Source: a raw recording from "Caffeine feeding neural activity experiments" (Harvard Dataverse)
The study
Five starved, tethered female Drosophila were imaged in 4-min trials before, during and after drinking sucrose alone (one fly) or sucrose with 8 mg/ml (one fly) or 40 mg/ml caffeine (three flies), to follow neural activity and behaviour around feeding. Controls are pre-feeding trials and the sucrose-only fly; trials of one fly are repeated measures.

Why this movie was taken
It is one whole post-feeding trial, starting 35.9 min after the start of the trial in which this fly drank 40 mg/ml caffeine + 8 mg/ml sucrose; it was not selected and may be uneventful. All neurons express GCaMP6f and tdTomato. Top left: two-photon cross-section of the cervical connective, dorsal up (inferred), GCaMP6f green (calcium), tdTomato magenta (anatomy), not motion-corrected; axons appear as ellipses, with the paired giant fibres at the dorsal midline. Top right: motion-corrected GCaMP dF/F (black 0 or less, blue 40%, red 100%, orange 200%, yellow 300%, white 400% or more), relative to this trial's dim frames; residual motion can mimic signal. Bottom: synchronised side view on an air-supported ball, head right, time-averaged so steps are unresolved. 243 frames, 0.986 s each, 0-239.5 s; 0.48 µm/px across.

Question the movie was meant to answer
Does calcium in the connective change during this trial, where and when, and how does it relate to the fly's visible behaviour?

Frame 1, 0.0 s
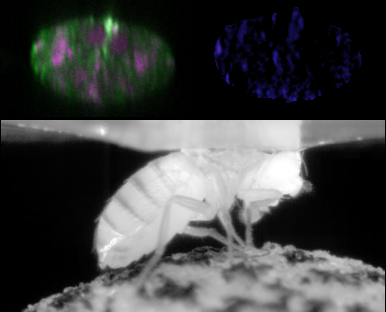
The cervical connective is the cable between brain and ventral nerve cord: descending axons carry motor and state commands to the circuits that drive the legs, and ascending axons return information about body and limbs. Here it is cut across, so each ellipse is an axon or a bundle. The two large, dim tdTomato profiles flanking the dorsal midline are the giant fibres, known from other work as escape-command neurons. When axons fire, calcium enters and GCaMP6f brightens, while tdTomato mainly marks anatomy.

The trial asks whether this traffic is altered about 36 minutes after a high caffeine dose. Caffeine is known to block adenosine receptors in mammals, inhibit phosphodiesterases and, at high concentrations, release calcium from internal stores, so it could change firing or calcium handling directly.

At the start the connective is close to its baseline. Most of it shows only weak, scattered dF/F, with one small focus at a lateral edge reaching about 60%, where residual motion could contribute. The GCaMP-bright dorsal midline tissue barely exceeds its own baseline, so it probably reflects high expression or resting calcium. The fly stands with sharply resolved legs planted on the ball and a broad abdomen, consistent with a recent meal but not proof of one.

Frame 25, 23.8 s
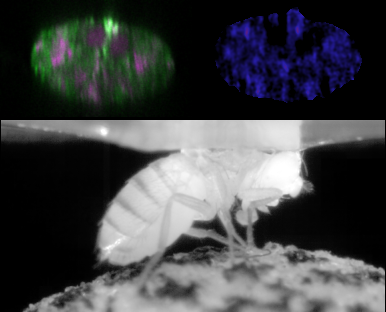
By the end of this interval, axons across both halves of the connective probably carry slightly more calcium. Weak dF/F grows patchily around 15 s, falls back, then climbs again from 20.8 s and at 23.8 s covers most of the section at roughly 20-40%, with a few small foci above that. It includes the dorsal midline tissue but spares the giant-fibre profiles, so this is unlikely to be a uniform brightening or escape-command activity. A rise that builds over about three seconds is more than a flicker, but many axons firing a little more, a diffuse arousal signal, or a focus shift could each explain it. The lateral focus seen at the start is gone within 2 s, so it was either brief or motion.

The legs stay planted, so no walking accompanies the rise. The abdomen draws in briefly around 5 s and more sharply at 17.8 s, about 3 s before the broad rise, and the parts beneath the head, possibly the proboscis, shift early on. Abdominal movement could send ascending feedback, but that link is a guess, and caffeine's role cannot be judged from this trial alone.

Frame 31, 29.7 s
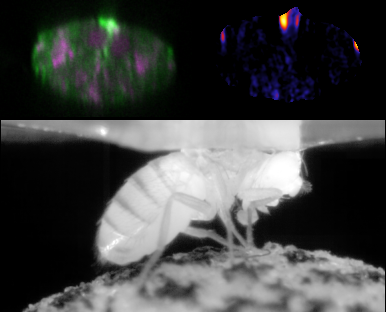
Calcium now rises strongly in a few superficial axon groups while the weak broad signal fades. The broad rise lasts through 24.7 s, so it was not a single-frame flicker, then drops to scattered dF/F by 27.7 s. Faint signal appears near the dorsal midline and at both lateral edges around 26.7 s, and within another second all three sites are strong. By 29.7 s the midline tissue exceeds 300%, a second focus has joined beside it, and one lateral site has begun to fade.

The midline tissue also broadens and brightens in raw GCaMP, and the lateral rims brighten while the tdTomato landmarks barely shift. This favours real calcium entry, although edge motion could exaggerate it. The near-simultaneous, bilateral onset suggests shared drive to distinct axon groups, perhaps firing together. Caffeine-triggered store release is possible but untested here. The giant fibres stay dark, and the legs remain planted with at most a slight abdominal adjustment, so no overt movement explains the rise.

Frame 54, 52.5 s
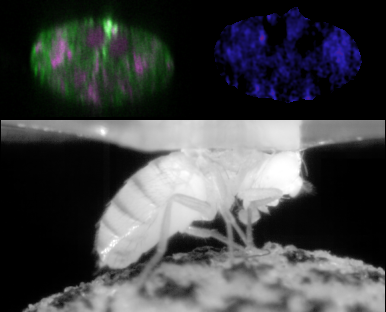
The same three sites brighten together twice more, so the focal event recurs rather than happening once. After fading by 33.6 s, the midline tissue and both lateral margins return at 34.6 s for about two seconds, then most of the connective stays quiet through 44.5 s. They reappear from 46.5 s, with midline tissue exceeding 300% at 47.5 s, about 20 s after the first onset. The three sites rise and fall almost in lockstep, so one shared drive to these axon groups is the simplest reading. All lie on the surface, where a repeated movement deforming the connective could also act, but GCaMP at least doubles there while tdTomato changes little, which favours calcium entry.

By 52.5 s the foci have faded and a weak rise covers much of both halves, strongest dorsolaterally and absent from the giant fibres. Broad signal preceded the first focal event but is seen after this one, so no fixed order emerges.

The legs stay planted. The abdomen extends slowly from about 33 to 46 s, then draws in at 49.5 s while the foci are already fading, perhaps a slow abdominal contraction. It is not clearly locked to the foci.

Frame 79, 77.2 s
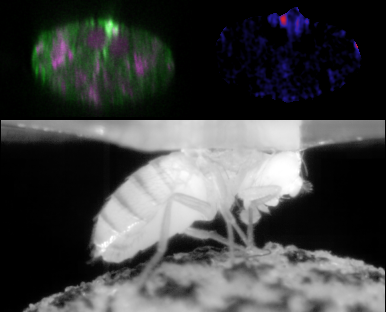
Many more axons now join the focal event, so activity probably spreads beyond the three surface sites. The midline tissue rises first, at 56.4 s, and exceeds 300% by 60.4 s with both lateral margins active. A weak general rise builds from 61.4 s, and by 65.3 s discrete profiles inside both dorsolateral halves also reach about 100-160%, while the giant fibres stay dark. This patchy interior pattern makes surface deformation alone unlikely, though distortion of the section could still contribute.

The interior axons fade by 68-69 s, while the midline and margins keep bursting until about 72 s, weaken by 74 s and partly return at 75-76 s. The surface sites still rise and fall together, so a shared drive remains the simplest explanation for them. The interior axons join only part of this train, so they probably receive an additional input or need a stronger one.

The legs stay planted through the peak. The abdomen draws in sharply at 65.3 s, near the height of the interior activity, which had begun to build about 4 s earlier. The contraction may belong to the same state or feed back onto these axons, but the abdomen then extends by 77.2 s while most of the connective is quiet, so the match is partial.

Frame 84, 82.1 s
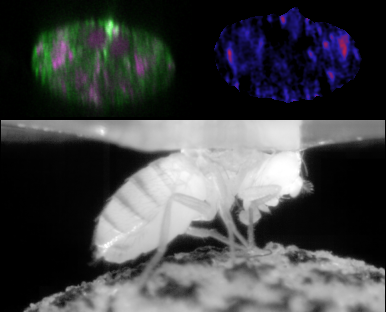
The connective passes from surface-focused to interior activity within about 2 s. The midline tissue rebounds to roughly 300% by 78.2 s with both lateral margins active, another burst in the train that began near 56 s, and these sites hold through 80.2 s. They then fade as discrete axon profiles in both dorsolateral halves brighten from 81.2 s, several nearing 100% by 82.1 s over a weak general rise. The giant fibres remain dark.

Interior signal follows the surface foci here, but broad signal preceded them in the first event and rose during them at 61-65 s, so no one order holds across events. The surface group may sometimes help recruit interior axons, or a common slow input may reach both at varying delays. A slow movement of the connective, relaxing at its edges as deeper axons shift through focus, could produce the same handover, although the tdTomato landmarks stay nearly fixed.

The legs remain planted and the abdomen makes only a slight adjustment, so the interior rise accompanies no overt action.

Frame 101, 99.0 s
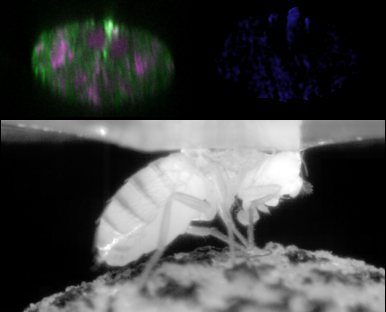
The connective returns to near baseline, but a pair of ventrolateral axon groups stays active longest. The broad dorsolateral activity wanes unevenly: one half fades after 85.1 s, while a small group in the other briefly brightens again at 88.1 s. From 85.1 to 93.0 s, one focus at a roughly matching position in each half holds at about 65-100%, then both fade from 96.0 s and are gone by 99.0 s. GCaMP6f usually decays within about a second, so these are probably left-right partner axons that keep firing, or clear calcium slowly. A sustained tissue shift is less likely but possible.

The pair stays bright without strong midline or lateral-margin signal, so its maintenance does not require continuing surface activity. Midline tissue remains only weakly raised, and the giant fibres stay dark.

The legs stay planted throughout. The abdomen makes a quick adjustment at 91.0 s while the pair is already declining, and its tip lowers slightly by 99.0 s, after the pair has faded. This activity therefore has no clear motor counterpart; a role in posture or internal state is a guess.

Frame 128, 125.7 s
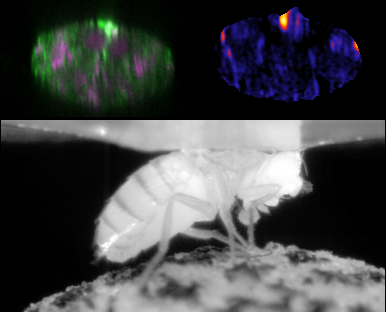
A further focal event builds, this time with interior signal first. Weak signal spreads through both dorsolateral halves at 102.9-107.9 s, then one discrete interior axon group reaches about 80% at 112.8 s. The lateral margin on that side starts to rise at 116.8 s, and the midline and opposite margin join within a second or two, with the midline above 300% by 118.8 s. All three fade by 122.7 s and rebound, so that midline dF/F again exceeds 300% at 125.7 s.

Since interior signal leads here, the suggestion that surface axons recruit the interior is weakened; linked groups under a fluctuating common input fit better. The gap of roughly 37 s since the last burst also argues against a regular rhythm.

The midline signal lies beside the tissue that is brightest at rest, which stays in place. A neighbouring axon group has therefore probably become active, and tdTomato there changes little, so tissue entering the plane is less likely. The giant fibres stay dark.

The legs remain planted. The abdominal tip lifts slightly by 112.8 s, before the midline rise, and moves again at 121.7 s, after it, so a shared visceral or postural trigger is possible but unproven.

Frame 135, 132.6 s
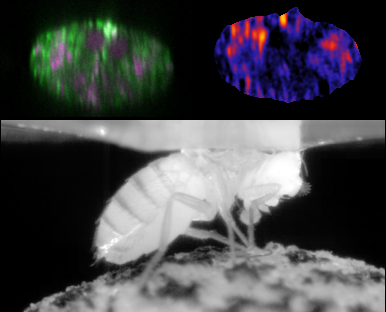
Many interior axons now become active together while the surface group is still on. The midline tissue and both lateral margins stay strong through 128.7 s while the interior is mostly quiet, with scattered foci below 100%. Discrete profiles in one half then brighten at 130.6 s and multiply at 131.6 s. By 132.6 s several exceed 100%, one reaches roughly 200%, and the opposite dorsolateral half has joined. Raw GCaMP also brightens in the first half while the tdTomato landmarks barely move, so calcium entry is likelier than tissue shift, though a focus change remains possible.

The strong rise follows the surface foci, although weak interior signal came before them, so the order is mixed. A lag of about 13 s after midline onset, or 7 s after its rebound, is far too long for a direct synaptic relay, so a slowly building input or neuromodulator is more plausible. The midline focus shrinks but persists, so the two phases overlap.

The giant fibres stay dark, the legs remain planted and the abdomen barely adjusts, so this surge accompanies no overt action.

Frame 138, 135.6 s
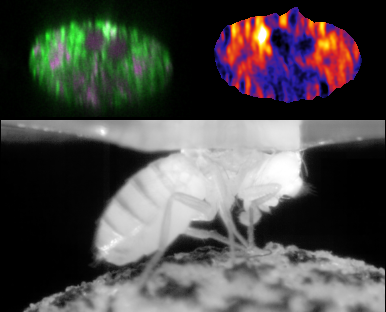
The surge becomes the broadest of the trial so far, recruiting axons through most of both lateral halves. The groups active at 132.6 s strengthen first: one dorsal group beside a giant fibre passes 300% at 134.6 s and about 400% by 135.6 s. Activity spreads around them ventrally and into the opposite half, with the largest jump in the last second. Raw GCaMP brightens on both sides while tdTomato landmarks barely shift, and the giant fibres and ventral midline stay low, so widespread calcium entry is likelier than tissue movement. Growth over several seconds fits a ramping shared drive, such as arousal or a state command. The midline surface group holds steady near 225-255%, so it does not scale with this surge.

The legs remain planted, but the antennal region and abdominal tip blur at 135.6 s, as they move. My last remark about no overt action no longer covers the whole surge: its beginning precedes this movement, but its steepest rise coincides with it, so motor commands, sensory feedback or shared arousal could contribute.

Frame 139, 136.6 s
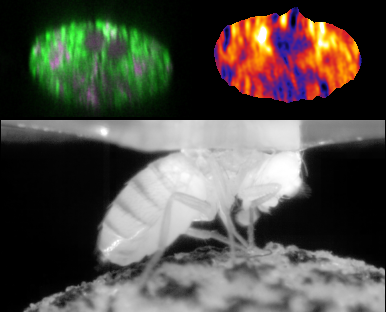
The surge becomes nearly connective-wide and more bilateral, with axons in both halves gaining calcium within one second. The half that lagged catches up: a dorsal group beside its giant fibre now reaches about 360%, roughly mirroring the group that led. Much of the lateral tissue reaches 100-200%, and signal extends toward the ventral midline. Such rapid, two-sided recruitment fits a shared arousal or motor-state drive, though ascending feedback could add to it. Small lateral and ventrolateral patches stay low and the tdTomato landmarks hardly move, so uniform brightening or a simple shift is unlikely.

The giant-fibre profiles rise only from about zero to 50-60%, which could be light spilling from neighbours or an early calcium rise of their own. The midline surface group also brightens now, so its independence from this surge is less complete than I said.

The abdomen draws in and its tip shifts forward, while the mouthparts move slightly and the legs stay planted. The connective's activity therefore accompanies a small postural movement, not walking; which drives which is unresolved.

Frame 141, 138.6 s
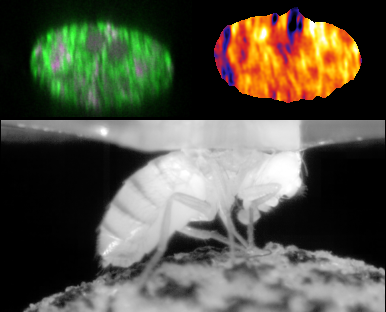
The surge fills nearly the whole connective, turning from a patchwork of active axons into an almost continuous rise. Calcium moves into the last quiet region, the ventral midline, which stays partly low at 137.6 s but reaches about 100-200% by 138.6 s. The leading dorsal group eases from about 400% to 370% as the ventral axons catch up, so this is spreading recruitment rather than one group growing. A progression over several seconds is slow for synaptic relay; a widespread neuromodulator, accumulating ionic change or caffeine-driven calcium release could each produce it.

One lateral edge and part of the dorsal midline surface stay near or below baseline while the opposite margin brightens; the section has shifted by under 1 µm, mainly ventrally, so these edges are unreliable, but that cannot explain the ventral rise.

The giant-fibre profiles now reach roughly 120-150%, so spillover alone is less certain; their own calcium may be rising. The legs show no escape, staying planted while the abdominal tip lowers and the mouthparts shift slightly.

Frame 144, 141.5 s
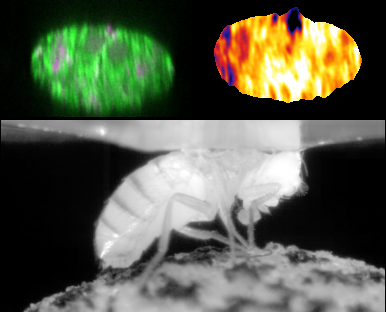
Calcium keeps climbing, and its peak moves into the ventral midline, the last region recruited. Axons there rise from roughly 100-200% to beyond 400% in places by 141.5 s. One dorsal half also strengthens, while lateral tissue in the other stays near 100-150%, so the connective is not simply brightening uniformly.

The giant-fibre profiles now reach about 200-300%, and their raw GCaMP grows about fourfold while tdTomato changes little, so most of this is probably their own calcium, although light from neighbours can still inflate dF/F in such dim profiles. Calcium entering nearly all axons, perhaps including escape neurons, without an escape looks less like a specific command. Spreading depolarization with a potassium surge is known in insect central nervous systems (PMC3236231, PMC5579280), but in locusts it is confined to neuropil and does not propagate into connectives (PMC5579280). Axons here might inherit depolarization from their parent neurons instead, or release calcium from stores under caffeine; neither is tested here.

At the dorsal midline surface GCaMP roughly halves while tdTomato drops far less, so calcium there mostly falls in truth. The abdomen slowly extends rearward and the mouthparts shift slightly over planted legs, perhaps reflecting altered muscle tone.

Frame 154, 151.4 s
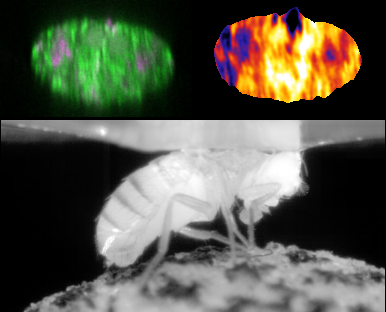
The surge peaks around 144 s and then begins a slow, uneven recovery, with calcium falling first in the lateral axons. Much of one dorsal half and the ventral midline exceeds 400% at the peak. From 146.5 s the lateral tracts dim, and by 151.4 s patches around the tdTomato-rich bundles in both halves are well down, lowest at roughly 0-40% in one half, while the ventral midline, the last large region recruited, stays near 300-400%. This last-on, late-off order fits a spreading disturbance followed by recovery, although slower calcium clearance or continued firing at the midline would look similar.

The giant fibres keep rising after the rest has turned, peaking near 350-400% at 148-150 s, about 5 s later than the section as a whole. A separate time course supports a real calcium rise within them, though neighbouring light may add to it. A decline over several seconds outlasts GCaMP6f's usual decay, so calcium entry or release probably continues.

The section slides about 3 µm dorsally at 145-149 s, so the neck or thorax probably moves, but dF/F falls smoothly through it. The legs remain planted without an escape. The abdomen flattens and its tip draws in slightly by 151.4 s, mostly after the peak, so this movement cannot explain the peak itself.

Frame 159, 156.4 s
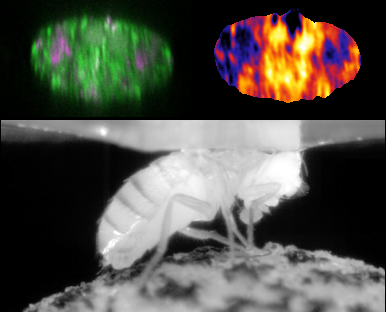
Recovery continues smoothly from the sides inward, leaving calcium high in a central column of axons. Around the tdTomato-rich bundles, lateral tracts return to baseline in one half and to roughly 0-40% in the other by 156.4 s. The ventral midline eases from about 300-400% to mostly 200-300%, and the dorsal flanks also decline.

The giant fibres stay near 330-370%, barely below their peak. The dorsal groups beside them, which were recruited first, have fallen from about 400% to 100-150%, so closeness to the midline does not set the pace and the last-on, late-off order broadly holds. The lowest ventral tissue, also recruited late, is already clearing faster than the ventral midline above it, so timing is not the whole explanation. Slow axons may clear calcium or restore ion gradients more slowly, or keep receiving input; large-calibre axons such as the giant fibres could plausibly clear calcium slowly because they have less membrane per volume. The giant fibres' raw outlines are clearer, making a real rise in them more credible, though neighbouring light remains possible.

The legs stay planted and the abdomen changes shape only slightly and gradually, so no visible action accounts for the sustained central calcium.

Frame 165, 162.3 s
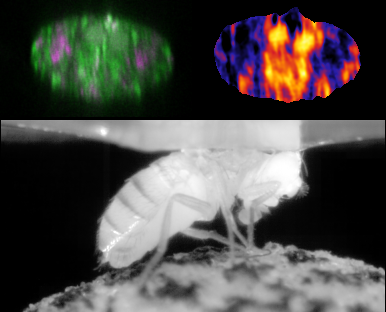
The connective keeps recovering, and the giant fibres now stand out as two of the slowest structures to do so. Lateral axons settle at roughly 0-40% in both halves by 162.3 s, and the ventral midline eases to about 150-250%. Two rounded areas matching the giant-fibre profiles stay near 300-350%, although much of the nearby tissue has dimmed. Spillover is therefore an increasingly poor explanation, and slow clearance from large axons fits better; persistent entry remains possible. Small ventrolateral groups and one lateral margin also stay raised, so neither central position nor axon size alone sets the recovery time.

The dorsal midline surface is still at or below baseline in dF/F, but its raw GCaMP begins to return beside persistent tdTomato. This supports a real calcium fall there earlier, with displacement a smaller part.

The legs stay planted with only slight abdominal and mouthpart shifts and the upper foreleg just starting to tilt upward, so prolonged giant-fibre calcium is not accompanied by an escape.

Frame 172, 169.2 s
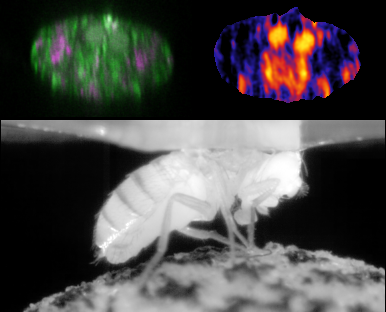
Recovery is now sorting axons by identity, with the giant fibres holding calcium while the tissue around them clears. Both giant-fibre profiles stay near 250-300%, and become sharply rounded islands as the surrounding dorsal tissue falls. Their raw GCaMP fills the same smooth outlines beside steady tdTomato landmarks, so calcium inside these axons is now the best reading, although their dim baseline exaggerates dF/F.

The ventral midline keeps draining gradually, mostly to about 100-200%, with its lowest part falling below 100% first. Two columns flanking its centre remain near 200-300%, and a ventrolateral group on each side also lingers. Large calibre therefore cannot explain every slow axon; differences in pumps, buffering or continued input probably contribute. The left-right matching suggests shared cell types rather than random patches.

Dorsal midline surface GCaMP brightens further in the raw image but stays near baseline in dF/F, so this is recovery, not a new focal event. The upper part of a foreleg lifts clearly by about 168 s with its foot still planted, and the abdomen extends slightly rearward with its tip raised. Posture is changing, but there is no escape.

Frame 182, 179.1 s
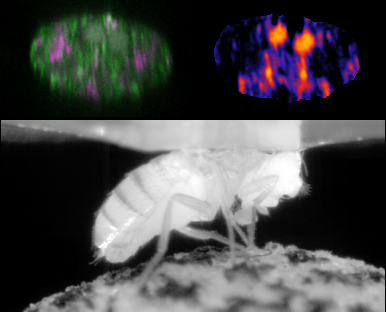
The connective is approaching baseline, leaving calcium mainly in a few left-right matched axon groups. The centre of the ventral midline clears from below upward, dropping from about 100-200% to mostly 0-40% by 179.1 s, with its lowest part at baseline. The two columns flanking it narrow but keep cores near 200% or more, and the ventrolateral pair persists near 100-150%. The giant fibres ease only slightly, to about 200-250%.

The ventral midline had exceeded 400%, at least as high as the giant fibres, yet clears sooner, so peak load does not set recovery time. The giant fibres' slow, smooth decline fits gradual pumping from large axons better than renewed bursts, though steady entry is possible. The smaller columns must be slow for another reason, perhaps fewer pumps or more buffering.

The dorsal midline surface dims again in raw GCaMP while its tdTomato stays near normal, so the recovery I described there did not hold and reduced firing is more likely than displacement. The upper foreleg completes its lift by about 171 s and stays raised, and the antennal region reaches forward at 174-178 s. Clearance runs smoothly through both movements, so it does not depend on them.

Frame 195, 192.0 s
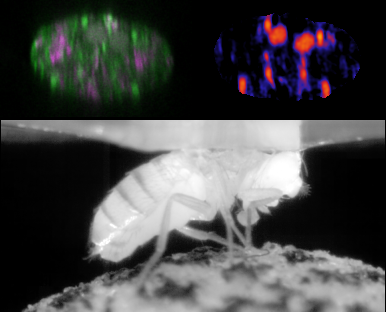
Axons are now being reactivated on top of the slow recovery. From about 185 s a dorsal group just lateral to each giant fibre begins to brighten, reaching about 150-200% by 192.0 s, and from 188 s the ventrolateral pair strengthens again while most other tissue clears. All four sites also form distinct GCaMP spots in the raw section beside steady tdTomato landmarks, so renewed firing in left-right partner axons is likely. The ventrolateral pair is therefore not simply slow to clear, as I implied.

The giant fibres keep declining smoothly, to roughly 150%, and the paired columns thin, consistent with continued calcium removal in these axons.

The fly also changes leg posture: between 183 and 188 s the upper foreleg, held raised until then, lowers back toward horizontal and stays there. The movement starts a second or two before the dorsal pair and several seconds before the ventrolateral pair, which fits ascending leg-position feedback, though a postural command with a slow calcium rise remains possible. The abdomen also extends slightly rearward, so body posture is another candidate.

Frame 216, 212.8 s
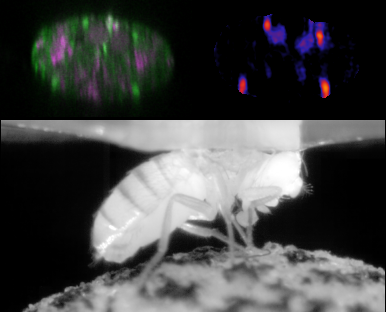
The slow calcium recovery now nears completion, while the reactivated axon pairs stay on, so clearance and continuing activity separate clearly. The giant fibres fall smoothly from about 150% to roughly 40-60% by 212.8 s, and their raw profiles lose GCaMP relative to steady tdTomato. The paired columns fade alongside them, and most other tissue reaches baseline. Giant-fibre decline shows no obvious slowing, unlike a simple exponential; rate-limited pumping or GCaMP6f's nonlinear response could explain this.

The ventrolateral pair instead strengthens to about 200% around 201.9-205.9 s, as does the stronger dorsal group beside one giant fibre, before both begin to ease. This rise during general clearance supports renewed firing rather than slow removal alone, though the dorsal edge may include residual motion.

The foreleg keeps its lowered posture even as the paired signals ease, so they could help hold it or report it, but do not track it tightly. The abdomen draws in slightly by 209.8-212.8 s, near that easing, leaving an abdominal link possible.

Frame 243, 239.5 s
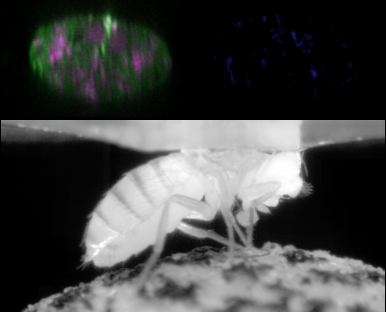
The connective returns to baseline and slightly below it, so even the trial's largest calcium rise proves reversible. The reactivated pairs switch off first and unevenly: the dorsal groups beside the giant fibres have largely faded by 217.7 s, as has one ventrolateral partner, while the other stays near 100% until about 217 s and is gone by 230 s. These partners therefore share activity but can stop separately.

The giant fibres fade slowly, to faint traces by 235.5 s, roughly 90 s after the surge peak, leaving their raw profiles mostly tdTomato. Their decline does slow at the end, so my remark about no slowing was incomplete; a late tail fits pumping that weakens as calcium falls. Most other tissue now has raw GCaMP about 10-20% below its level before the surge, with tdTomato down only a few percent, which hints at reduced resting calcium or activity, though these dim frames also help set F0. Raw GCaMP at the dorsal midline surface recovers only partly.

The foreleg stays mostly low, lifting slightly near 217 s as the pairs go quiet, so their activity is not needed to hold it. The abdomen extends rearward while the connective is nearly silent, and a hindleg and the ball shift slightly at 227-234 s without walking. Whether caffeine caused the surge needs the control trials.

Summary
The cervical connective carries descending commands and ascending feedback. From 26.7 s, axon groups at the dorsal midline and both lateral margins flash together in irregular bursts, clustered at 27-36, 47-49, 56-81 and from 118 s. Dorsolateral axons join some bursts, in no fixed order. From 130.6 s a much larger rise develops: dorsal groups lead, both halves join by 136.6 s, and the ventral midline and giant fibres follow by 138.6-141.5 s. At the peak, about 144 s, roughly nine-tenths of the section exceeds 100% and much exceeds 400%.

Lateral and dorsal tracts recover first. The giant fibres peak about 5 s late, stand out at roughly 300-350% at 162.3 s, and take about 90 s to fade. Paired dorsal and ventrolateral groups reactivate at 185-212 s, on top of this clearance. By 239.5 s most tissue sits slightly below its earlier GCaMP level. The near-total, sequential recruitment looks unlike a specific command, but its mechanism was not tested.

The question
Partly answered. Calcium clearly changes: the dark giant fibres and modest activity at 82.1 s, the widespread surge at 136.6 s, the persistent medial signal at 162.3 s and the quiet section at 239.5 s show this. Raw GCaMP changes match, and tdTomato rises only by what GCaMP light leaking into its channel would add, so focus or tissue shift is a poor explanation, although the section does slide by a few micrometres.

The behavioural link is limited. The fly neither walks nor escapes. The abdomen draws in at 65.3 s near the interior peak and at 136.6 s in the surge's steep rise, but also at 17.8 and 49.5 s without strong interior activity. A foreleg is raised from about 162-171 s, lowered at 183-188 s and lifted slightly near 217 s; the paired reactivation begins just after the lowering. Time-averaged video could hide brief movements. Four trials from other flies (two unfed, one low dose, one high dose at 19 min) show surface foci but no surge; at most 8% of their section exceeds 100%. None is this fly or sucrose alone, so caffeine remains unproven.

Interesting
1. The surge spreads over seconds, from dorsal groups to the ventral midline. It could be calcium store release, or depolarization inherited from the parent neurons; spreading depolarization is known in insects but reported not to enter connectives (PMC5579280). I am confident of the order, but unsure of the mechanism. Potassium and voltage recordings, with store-release block and sucrose-only trials, would separate these.

2. The giant fibres hold calcium long after their neighbours clear, without an escape. Slow extrusion from large axons, or failed spiking under depolarization, could explain this. I am confident calcium is raised, since their raw GCaMP rises five- to sixfold, though dim baseline inflates dF/F. Giant-fibre-only GCaMP with electrophysiology, and altered pump expression, would test it.

3. The dorsal midline surface falls to about half its GCaMP while most axons rise, with tdTomato down far less, and it recovers only partly, to about 80%, by 239.5 s. This could mean silenced tonic firing or modulatory input. I am fairly sure of the fall. Volumetric imaging and a driver for these cells would test its cause.

